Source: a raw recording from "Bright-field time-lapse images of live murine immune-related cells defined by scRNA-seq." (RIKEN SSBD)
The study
Single live mouse cells were filmed in bright field (Nikon Ti2-E inverted microscope, 20x objective), then isolated by an automated cell picker and profiled by single-cell RNA sequencing, which gave each cell its type. One set covers three cell lines (T cell, leukemia, hematopoietic progenitor); the other covers primary peripheral blood mononuclear cells (CD4+ T, CD8+ T and B cells).

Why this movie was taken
It is one of many recordings in a collection that pairs a live cell's images with its sequencing-defined type; it was not chosen for an event. It shows one primary mouse B cell. There is no label or reporter: grey level is optical contrast and depends on focus. One focal plane; 30 frames, 1 min apart, 0 to 29 min. The field is a 32 x 32 µm crop, enlarged 4x (bicubic) from 100 x 100 px, so 0.08 µm per pixel as shown; contrast is fixed and no frames were dropped or averaged. The crop appears re-centred on the cell in each frame (inferred), so travel across the dish cannot be read. Any other cell in view is of unknown type. No treatment, stimulus or control is recorded; medium, temperature and substrate are unknown.

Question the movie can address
What do this cell's outline, size and internal contrast look like over 29 min, and do they change?

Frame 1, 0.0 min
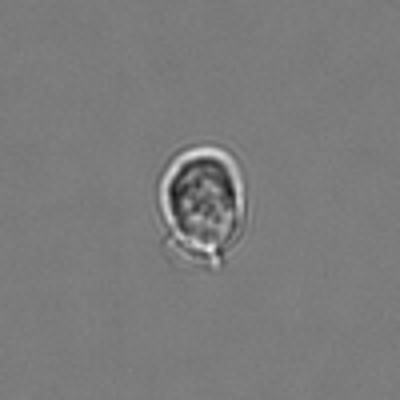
This is a single primary B cell from mouse blood, identified afterwards by its sequenced transcriptome. A resting B lymphocyte is mostly nucleus, with compact chromatin, wrapped in a thin layer of cytoplasm holding a few mitochondria and little secretory machinery. Beneath its membrane, cortical actin and myosin, linked to the membrane by ERM proteins, set its shape. In other work, circulating lymphocytes are round and covered in microvilli, and when they polarise they form a broad front and a narrow rear, the uropod. With no recorded stimulus, the movie asks how much an isolated cell reshapes itself over half an hour.

The cell is now about 6 by 8 µm, within the range of a small, unactivated lymphocyte, and its dense, well-bounded body fits an intact membrane. It is not spherical: one end is smooth and domed with a strong refractile rim, while the other narrows, loses that rim along one flank, and carries a small stub about 1 µm long, with a fainter speck at the opposite corner of that end. The weak rim suggests that this end is thinner or lies at another height. The asymmetry would fit a polarised cell with a uropod or retraction fibre, but the stub could also be a small bleb or attached debris; one frame cannot decide.

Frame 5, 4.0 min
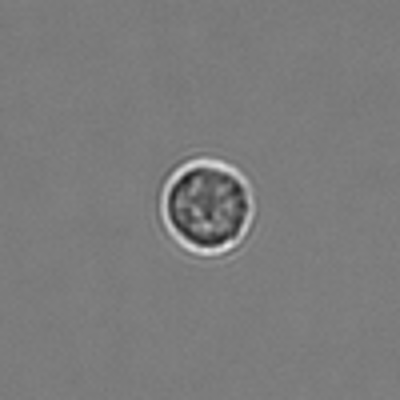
The B cell gives up its elongated shape and rounds up within about three minutes, a speed that fits active actomyosin remodelling rather than growth or swelling. The terminal stub is gone by 1 min, while the cell is still elongated. By 2 min it is pear-shaped: a narrow, darker, more uniform cap sits on a broad, mottled body, with shoulders between them. The cap is probably organelle-poor cytoplasm in a protrusion, with the nucleus in the body behind it. Within the next minute the cap is absorbed, so the cell is nearly circular at 3 min, and it stays so at 4 min, about 7 µm across.

The pear stage supports the earlier idea of a polarised cell, although the stub could have been retracted, shed or moved out of focus. Myosin tension spread more evenly around the cortex, perhaps with loosened adhesion, could round the cell and hold it round. Tilting onto its end is less likely alone, because the width increased from about 6 µm. Re-centring hides whether the body moved into the cap or the cap pulled back.

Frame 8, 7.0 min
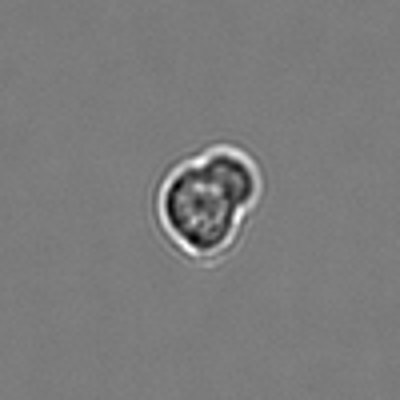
The B cell switches repeatedly between round and polarised shapes, so its rounding at 4 min was a pause rather than a settled state. By 5 min it is a teardrop with a speck about 1 µm across at its narrow tip, by 6 min it is round again, and by 7 min it has pushed out a broad lobe. A similar speck returning at a narrow end makes a uropod-like tail or retraction fibre more likely, though sticky debris remains possible.

The lobe, about 4 µm wide, joins the body through a shallow waist, while the opposite end tapers. Cortical myosin is probably squeezing the body and driving cytoplasm into a weaker region as a large bleb, or actin polymerisation is extending a pseudopod; one-minute sampling cannot separate them. Division is unlikely, because this unequal shape arose from a small round cell within a minute without visible mitotic preparation. Apoptotic blebbing is not excluded, but the earlier reversible changes favour a living, motile cortex.

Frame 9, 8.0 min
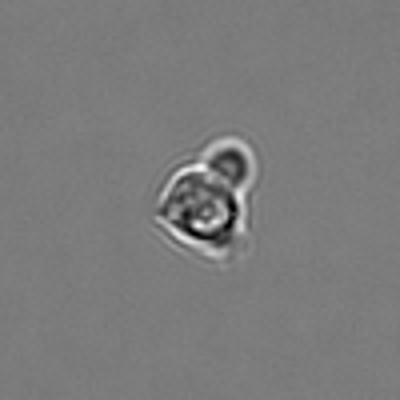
The B cell sharpens its polarity: the lobe persists and narrows from about 4 to 3 µm, while the opposite end of the body flattens between two pointed corners. The lobe stays continuous with the body but looks more uniform inside, which fits organelle-poor cytoplasm, with the nucleus probably held behind the neck. Its wider, softer rim suggests that it also sits at another height, which would blur its contents. A bleb now being drawn back by a rebuilt actin cortex, or a pseudopod with a contractile ring at its base, would both look like this.

The pointed corners add new evidence. Cortical tension alone rounds a free cell, so a straight edge between sharp points suggests that the membrane is held there, probably by adhesions. The edge could be a contracting rear with short retraction fibres; equally it could be a spreading front, and then the narrow-necked lobe would be the uropod. A faint blur beside one corner could be such a fibre out of focus, or debris. The first frame also had specks at two corners, so this kind of held end recurs, but which end leads cannot be read. The internal pattern has rearranged too, but rotation or a focus shift could explain that.

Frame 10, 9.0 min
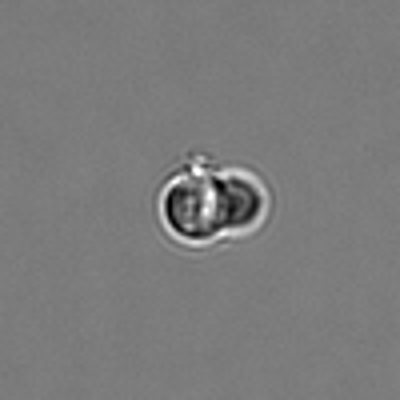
The B cell has let go of its flattened, pointed end and moved more of its volume into the lobe. The main body is now smooth and rounded, about 6 µm across, while the lobe has broadened from about 3 to 4–5 µm and the waist is wider. This argues against the lobe being a bleb in retraction, as suggested at 8 min. More likely, cortical contraction is pushing cytoplasm through the neck, perhaps with part of the nucleus, although a new lobe could have replaced the old one within the unsampled minute.

The lost corners fit released adhesions or retracted fibres. A bright, specked projection now sits on the body's flank beside the waist, rather than opposite the lobe, which weakens the simple front-and-uropod reading. It could be a surface fold, small bleb or clinging debris. The bright band across the body may mark a nuclear edge or folded membrane. The two-lobed outline resembles cytokinesis, but its rapid changes make ongoing cortical remodelling more likely.

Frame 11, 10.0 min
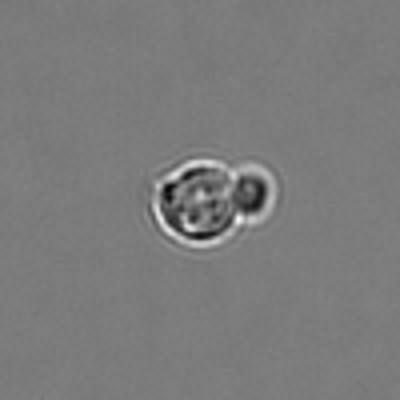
The B cell has shifted volume back out of the lobe and tightened the neck. The main body has widened from about 6 to 6.5 µm, while the lobe has shrunk to about 3–3.5 µm and become nearly round, meeting the body at sharp notches. A round lobe on a narrow base is what fluid pressure produces under weakly supported membrane, so a bleb now looks more likely than an actin-driven pseudopod. Two points temper this. Blebs inflate over tens of seconds [PMC9337749], whereas this lobe, if it is one structure, has lasted since 7 min; and a uropod raised off the dish would also be a round, narrow-necked knob. Its wide, soft rim suggests that it does sit outside the focal plane, making its size less certain.

The mottled texture fills the body and the lobe stays plainer, so the nucleus probably remains in the body; the transfer into the lobe suggested at 9 min was either brief or partial. Myosin at the neck could be narrowing it, though tension in the body cortex alone might suffice. The flank projection and bright band are gone, and a small shoulder now lies opposite the lobe, perhaps from a new fold or rotation. Continuity through the neck is unresolved, so pinching off cannot be excluded.

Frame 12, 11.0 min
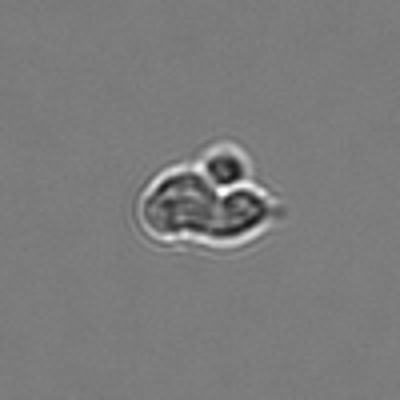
The B cell has stretched from a nearly round body into a bent one about 10 µm long, with a broad end and a narrower, tapered end, and its projected area, lobe included, is about a fifth larger than at 10 min and the largest so far. A cell cannot gain that volume in a minute, so it has probably flattened against the dish, or swung height into the image plane. The two ends join through a visibly continuous waist, so a contractile band there, or a new protrusion from the body, could explain the shape. The interior now looks streaked rather than coarsely mottled, perhaps because the nucleus is being elongated, although rotation could also change it. A blurred speck again lies at the narrow tip, as at 5 min, strengthening the case for a tail or retraction fibre.

A small round, soft-rimmed lobe, about 3 µm across, sits in the notch between the ends, divided from the body by a bright boundary. If it is the 10 min lobe displaced, the bleb reading weakens: it may be a persistent, narrow-necked knob or an attached separate particle. Alternatively, the earlier lobe became the tapered end and this one is new. One-minute sampling cannot choose, and detachment is not shown.

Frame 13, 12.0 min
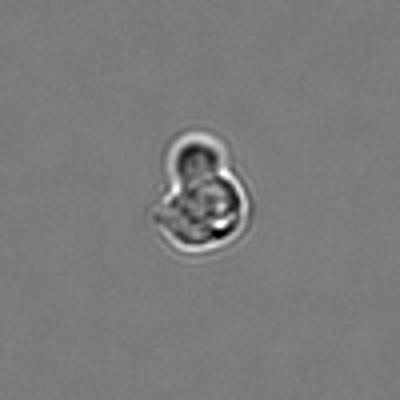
The B cell has pulled its stretched body back together, from about 10 µm long to a compact mass about 6 µm across, while keeping one blunt lobe about 3 µm wide, so that body and lobe together span about 9 µm. Shortening the body this much within a minute fits cortical actomyosin contraction, though some of the apparent loss could be the cell tilting. The lobe now opens into the body through a broad base without the bright boundary seen at 11 min, so if it is the same lobe, the attached-particle reading weakens. It could instead be the former tapered end, with the round lobe now overlying the body.

A pointed corner with a small speck now lies on the flank, roughly at right angles to the lobe. If it is the speck-tipped end of 11 min, the cell has turned; either way it hints at a retraction fibre but not at a simple front-to-rear axis. Inside, the streaks have given way to a rounded contour, perhaps a relaxed nucleus or an overlapping lobe. A new, strongly refractile spot near the edge opposite the lobe is probably a membrane fold or vesicle.

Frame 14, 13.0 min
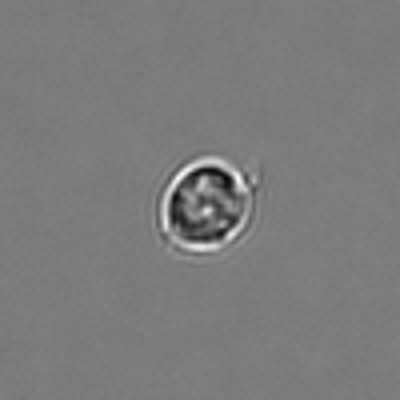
The B cell has taken its lobe back in and nearly rounded up again within a minute, its third compact state after those at 3–4 and 6 min. The body is now about 6.5 by 7 µm, up from about 6 µm, as expected if the lobe's contents flowed back into it, and no separate fragment lies nearby. This weakens the pinching-off and attached-particle readings and argues further against cytokinesis. Probably actomyosin rebuilt tension across the lobe's cortex while resistance elsewhere relaxed, although a lobe tilted above or below the body could be hidden.

The rounding is incomplete. A small speck with a faint, blurred extension sits just outside the flank roughly opposite the corner that carried one at 12 min, where the outline is slightly angled and its refractile rim breaks. A cell rotating with its tail, a new retraction fibre or clinging debris would all fit. The strongly refractile spot has gone, favouring a transient membrane fold over a lasting inclusion, but rotation or focus could also hide it. The mottled interior again fills most of the cell.

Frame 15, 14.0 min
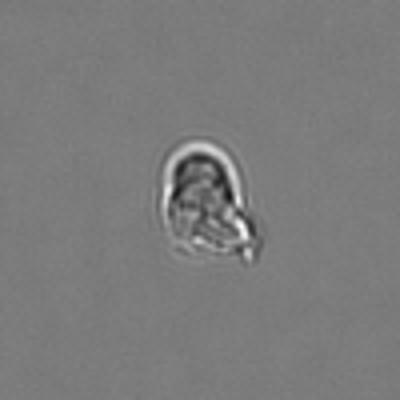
The B cell has broken out of its third rounded state and repolarised within a minute, stretching from about 7 to 9 µm long and narrowing to about 6 µm. One end is now a smooth dome, while the other is angular and drawn out to a corner tipped by a bright speck about 1 µm across. This closely resembles the first frame, so the cell seems to return to a preferred polarised form.

Streaks converge toward the corner, and its flank is strongly refractile, as expected if membrane and cytoplasm are pulled into folds there. Contracting myosin at a tethered uropod would do this, and the speck's direct contact with the corner strengthens the tail reading over loose debris. Inside the dome, a curved boundary sets off a cap, possibly cytoplasm ahead of the nucleus. The fainter edge beside the corner could be thin, spread cytoplasm or membrane out of focus. If it is a spreading lamella, the angular end could instead be the front; re-centring hides the direction of travel.

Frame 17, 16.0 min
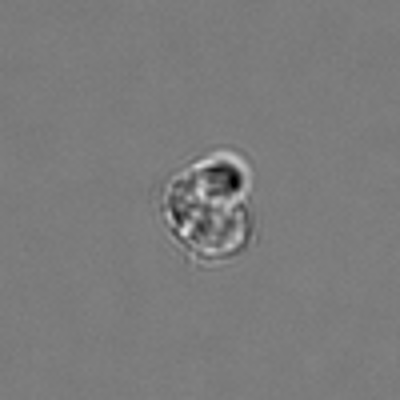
The B cell gives up its tethered, angular end and turns the domed end into an off-axis lobe, another turn between tailed and lobed shapes. By 15 min the corner and its speck are gone and that end is broadly rounded, as expected if a tail was retracted or its adhesion let go. A lobe about 3.5 µm wide bulges at the other end, set off by a notch on one flank only, so it stays broadly continuous with the body. The cap seen inside the dome at 14 min may have become this lobe.

By 16 min the notch lies on the opposite flank, making the outline nearly a mirror image. Turning in the focal plane cannot produce that; the cell either rolled about its long axis or closed one cortical furrow and opened another. A one-sided furrow that shifts also fits poorly with cytokinesis. At the same time the body loses most of its refractile rim while the lobe keeps a wide, soft one. A body flattened on the dish under a raised lobe would look like this, though a focus shift would contribute. The lobe is now darker and divided from the mottled body by a bright boundary, perhaps organelle-poor cytoplasm ahead of the nucleus or a raised uropod-like knob; height alone could also darken it.

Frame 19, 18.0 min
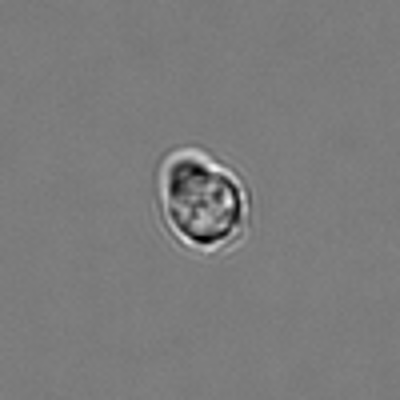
The B cell becomes compact and then bulges again at roughly the same end, which looks like a retract-and-protrude cycle, though the lobe may never have been fully withdrawn. By 17 min the notch has gone, leaving an egg about 6 by 7 µm, as expected if actomyosin tension merged the lobe with the body. Yet a dark crescent under a wide, soft rim still covers the blunt end and one flank, edged inside by a bright patch, so the lobe could be overlying the body instead. By 18 min a lobe about 3 µm wide stands out again, with a shallow notch on one flank and a broad opening into the body. It could be a new bleb or pseudopod beside the old site, or the same lobe brought back into view as the cell turned.

The mottled body stays distinct from the darker lobe, again suggesting that the nucleus lies behind it. Opposite the lobe, a faint angular margin now extends just beyond the dark rim, perhaps a membrane fold or the start of a tail. The body's rim is regaining strength after 16 min, which could mean a rounder, steeper-sided body, but a focus shift would also produce it.

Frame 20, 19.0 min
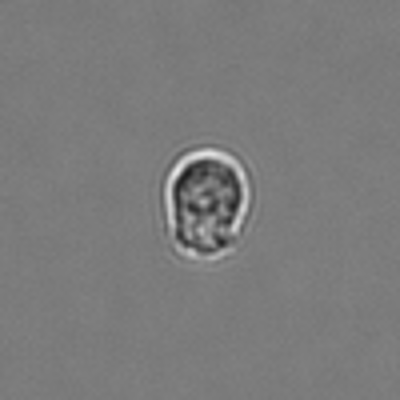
The B cell replaces its off-axis lobe with a single broad dome and becomes thumb-shaped, about 6 by 8 µm, turning from the lobed shape back toward the polarised form of 0 and 14 min. The notch has gone and the flanks run smoothly from the dome, as expected if the furrow relaxed and the lobe's base widened until it became the whole end. Rolling about the long axis could also hide the notch.

The opposite end is now irregular, with a small indentation and a blunt corner where a faint angular margin lay at 18 min. That continuity favours a membrane fold or early tail, probably gathered by local myosin contraction, but no clear speck or drawn-out fibre marks a tether. Plainer, darker material still lines the dome while coarser mottling lies behind it, fitting cytoplasm ahead of the nucleus. The heavy dark margin has softened, while the bright rim around the dome is even and strong again, so the dome is probably one smooth, steep-sided surface, though a focus shift would look the same.

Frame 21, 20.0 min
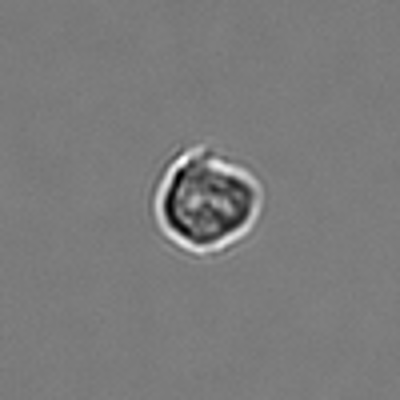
The B cell shortens slightly from its thumb shape and broadens into a compact, faceted body about 7.5–8 µm across. Its width grew from about 6 µm while its projected area rose slightly, so this is redistribution of contents within a minute rather than shrinkage, and cortical contraction along the long axis could drive it. Unlike the smooth circle at 4 min, the outline has fairly straight stretches meeting at blunt corners, suggesting uneven cortical tension or local attachment.

One corner is drawn to a small peak where the margin is interrupted and a short, faint edge runs outward, probably a membrane fold or the base of a tail. It lies where the smooth dome was, nearly opposite the indented corner of 19 min. Either the cell turned and carried that corner round, or the old fold relaxed and a new one formed. The plainer cap inside the dome is no longer distinct, so the supposed front has been lost or turned from view.

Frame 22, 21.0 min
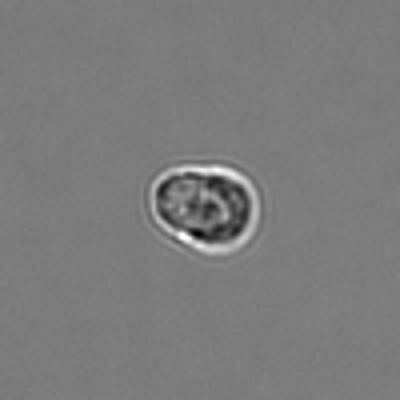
The B cell loses its corners and lengthens again within a minute, from a faceted body about 7.5–8 µm across to a smooth egg of roughly 6 by 8.5 µm. Narrowing across one axis while lengthening along the other fits redistribution of its contents under uneven cortical tension, although tilting could contribute. The small peak and its outward edge have gone without a visible tail forming, so a transient membrane fold now looks likelier than a tail base; rotation could still hide it.

One flank dips slightly, and the opposite flank is flattened beside a small, strongly refractile spot. Together they may mark a weak contractile waist with a membrane fold, but the broad opening between the ends gives no sign of division. In the broader end, a curved boundary again sets off a darker cap, as at 14 min. This could be cytoplasm beyond the nuclear edge, suggesting that the cap missing at 20 min had turned from view or has re-formed.

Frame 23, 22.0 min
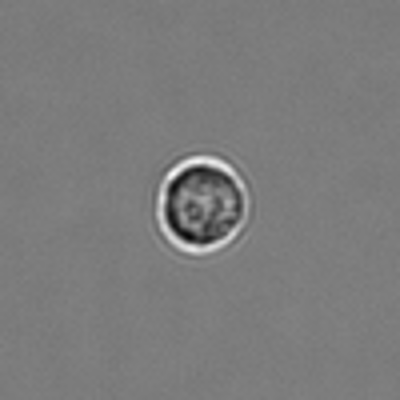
The B cell rounds up again within a minute, its fourth compact state after those at 3–4, 6 and 13 min. It shortens from about 8.5 to 7 µm and widens from about 6 to 7 µm, so its projected area falls by less than a tenth, as expected if the contents were redistributed rather than lost. Actomyosin tension probably became more even around the cortex, although viewing the egg obliquely could contribute. The shallow waist and its refractile spot vanish together, supporting a transient membrane fold at a weak furrow and giving no sign of division.

The rounding is not quite complete: one side remains slightly flattened and meets a blunt corner, so tension may still be uneven there. A small curved boundary lies just inside that side, perhaps a remnant of the darker cap or a fold. Elsewhere, a ring-like feature about 1.5 µm wide has come into view; it could be a vesicle, a chromatin clump or an effect of focus.

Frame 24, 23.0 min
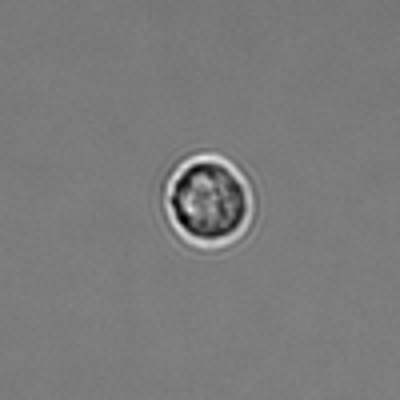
The B cell holds its rounded state for a second minute, as it did at 3–4 min, instead of repolarising at once as it did after 6 and 13 min. Its outline is slightly smaller, about 6.5 by 7 µm, perhaps because the cortex pulled it taller out of the plane; a focus shift could do the same, so this is not evidence of lost volume.

Holding round does not mean the cell is inactive. The side flattened at 22 min has filled out and its blunt corner is gone, while another flank is now fairly straight and a tiny kink interrupts the margin across the cell from it. Cortical tension is probably still uneven and shifting, with the kink a small membrane fold or local attachment, although rolling could carry the same features round. The ring-like feature and curved boundary have disappeared and the mottling is rearranged, which weakens the case for a lasting vesicle but also fits rotation. No lobe or tail is visible.

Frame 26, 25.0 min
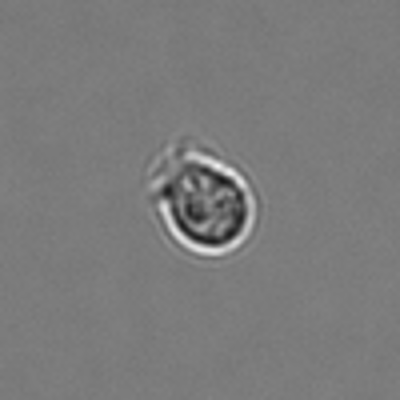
The B cell ends its longest rounded pause, about 22 to 24 min, by suddenly repolarising and pushing out a thin, broad protrusion. At 24 min it is still almost circular, about 7 µm across, with only a tiny kink in the margin. By 25 min the body is slightly elongated, and at one end its refractile rim is interrupted across about 3 µm. Faint, roughly parallel edges extend some 1.5 µm beyond that gap.

Unlike the earlier dark, rounded lobes, this extension has little optical contrast and an angular margin, so it is probably a thin lamella or membrane ruffle driven by actin polymerisation. A bleb or a fanned-out tail outside the focal plane remains possible. Membrane rupture seems unlikely, because the body keeps its size, dense texture and sharp rim elsewhere. A dark point at one edge of the gap may be a fold at the protrusion's base. The 24 min kink could have preceded it, but rotation prevents matching their sites.

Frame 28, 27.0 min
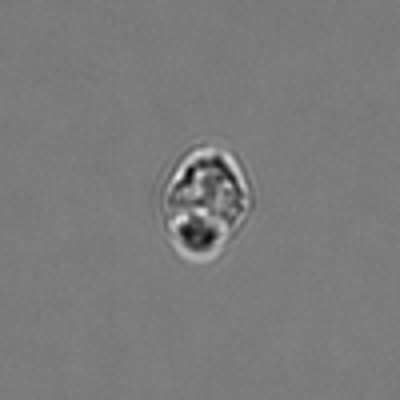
The B cell replaces its thin ruffle with a compact, steep-sided lobe, returning to the two-part form seen at 11 and 16 min. By 26 min the 25 min extension has shrunk to a faint flap about 1 µm beyond the rim. It now lies on a different side, so either the cell turned or a new flap formed; its transience fits a membrane ruffle better than stable spreading. A shallow dent on the opposite flank suggests uneven cortical contraction.

By 27 min the cell has stretched to about 9 µm, and a dark, round lobe 3.5–4 µm wide is divided from the mottled body by a bright boundary. The lobe could be a pressure-driven bleb. However, the body beside it is angular and weakly rimmed, as if thinner and spreading, so the lobe could also be a raised uropod-like knob at the rear. Either could sit above or overlap the body, so the boundary does not show separation.

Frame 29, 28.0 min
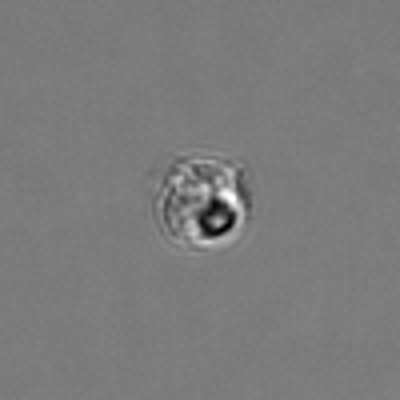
The B cell draws its two-part form into a compact outline without visibly reabsorbing the lobe. It shortens from about 9 to 7 µm, but the lobe remains as a sharply bounded, strongly refractile dome about 3–3.5 µm wide, now largely inside the cell's silhouette. The likeliest reading is that the lobe has swung over or under the body, or that the body has spread around its base. This supports the overlap suggested at 27 min and does not show detachment.

This roundness differs from the 22–24 min pause: the mottled body has a faint rim, as expected if it is flatter and spreading, whereas even cortical tension would make it steep-sided. A focus shift could also weaken the rim. The lobe's bright centre within a dark ring probably reflects lens-like curvature; a large vacuole is possible, but continuity with the earlier lobe makes it less likely. A faint extra edge along the neighbouring flank may be a thin membrane flap. A bleb and a raised uropod-like knob both remain possible.

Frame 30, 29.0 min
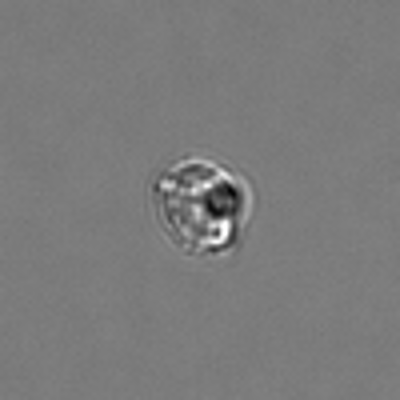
The B cell keeps its compact, roughly 7 µm form but is still reorganising its surface. A dark dome about 2.5–3 µm wide remains near one margin, probably the 28 min lobe shifted or turned. Its bright centre has largely gone, which fits a change in curvature or height better than a stable vacuole. Beside it, a bright crescent about 2 µm across now curves round a dark point, perhaps a membrane fold or second small bleb at another height. Across the cell, a corner tipped by a small dark speck has appeared, consistent with a local attachment or short retraction fibre, though debris remains possible.

The movie ends with the cell still unsettled. Over 29 min its shape changed repeatedly, without a lasting change in projected size or any visible division, detachment or lysis. This favours a living cell with a continually remodelled actomyosin cortex, though without markers neither the mechanism nor early apoptosis can be settled.

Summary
A small B lymphocyte is mostly nucleus under a thin actomyosin cortex. From other work, myosin tension rounds such cells, local weakness lets pressure push out blebs, and actin polymerisation drives pseudopods and ruffles. This cell moved repeatedly between round, tailed and lobed shapes, often within one minute.

It began elongated, with a stub at its narrow end (0 min), and was round by 3 min. A lobe formed at 7 min and changed in size and neck width through 12 min, while the cell stretched to about 10 µm at 11 min. It was nearly round at 13 min, drawn to a speck-tipped corner at 14 min, and lobed at 15–16 and 18 min. Its longest round pause ran from about 22 to 24 min. A thin, ruffle-like extension appeared at 25 min and a lobe at 27 min, and the cell ended compact but folded at 29 min. Uneven, shifting cortical tension probably drove most of this, but rolling and focus shifts contributed an unknown share.

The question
The movie answers clearly that the outline changes and only partly what happens to size and internal contrast. The outline ranges from a near circle about 7 µm across (3–4, 6, 22–24 min) to elongated (0, 14 min) and two-lobed forms (10, 16, 27 min). Projected area peaks at 11 min, about 40% above the round state, probably by flattening, then returns, so size shows no lasting trend; one focal plane cannot give volume. Internal contrast changes throughout: mottling rearranges, dark lobes come and go, and bright boundaries appear (16, 27–29 min). Mottling rearranges about as much between minutes in two B cells of this collection that stay round, so it need not reflect shape change. Those two never elongate in 29 min, whereas a third cycles through similar domed and tailed forms: the behaviour is neither unique nor universal, and how common it is remains open. Mechanism and travel remain unanswered.

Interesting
1. The cell alternates between round and polarised shapes, with round or nearly round states at 3–4, 6, 13 and 22–24 min. This could be excitable cortical contractility or failed attempts to migrate. The alternation is clear, its regularity is not. Faster 3D imaging of many B cells carrying F-actin and myosin reporters, with and without myosin or Arp2/3 inhibitors, would test it.

2. The lobes look darker and plainer than the mottled body (10, 16, 27 min), perhaps because the nucleus stays behind the neck. They could be blebs, pseudopods or raised uropod-like knobs, so which end leads is unknown. Confidence is low to moderate, since their wide, soft rims suggest another height, which also darkens and blurs them. A live DNA dye, a membrane dye, an F-actin reporter and a uropod marker such as CD44 or PSGL-1 would separate these. Annexin V with a caspase reporter would test for early apoptosis.

3. Specks recur at narrow ends or drawn-out corners (0, 5, 11, 12, 14, 29 min), and the other shape-changing B cell also carries them at its narrow end, which favours tails or retraction fibres over debris. The body's refractile rim weakens at 16–17 min, recovers by 19 min and weakens again at 27–29 min, so flattening, if real, is intermittent rather than a late trend. Confidence is low, because focus could do the same. Interference reflection microscopy on adhesive and non-adhesive substrates would show contacts and distinguish them from debris.

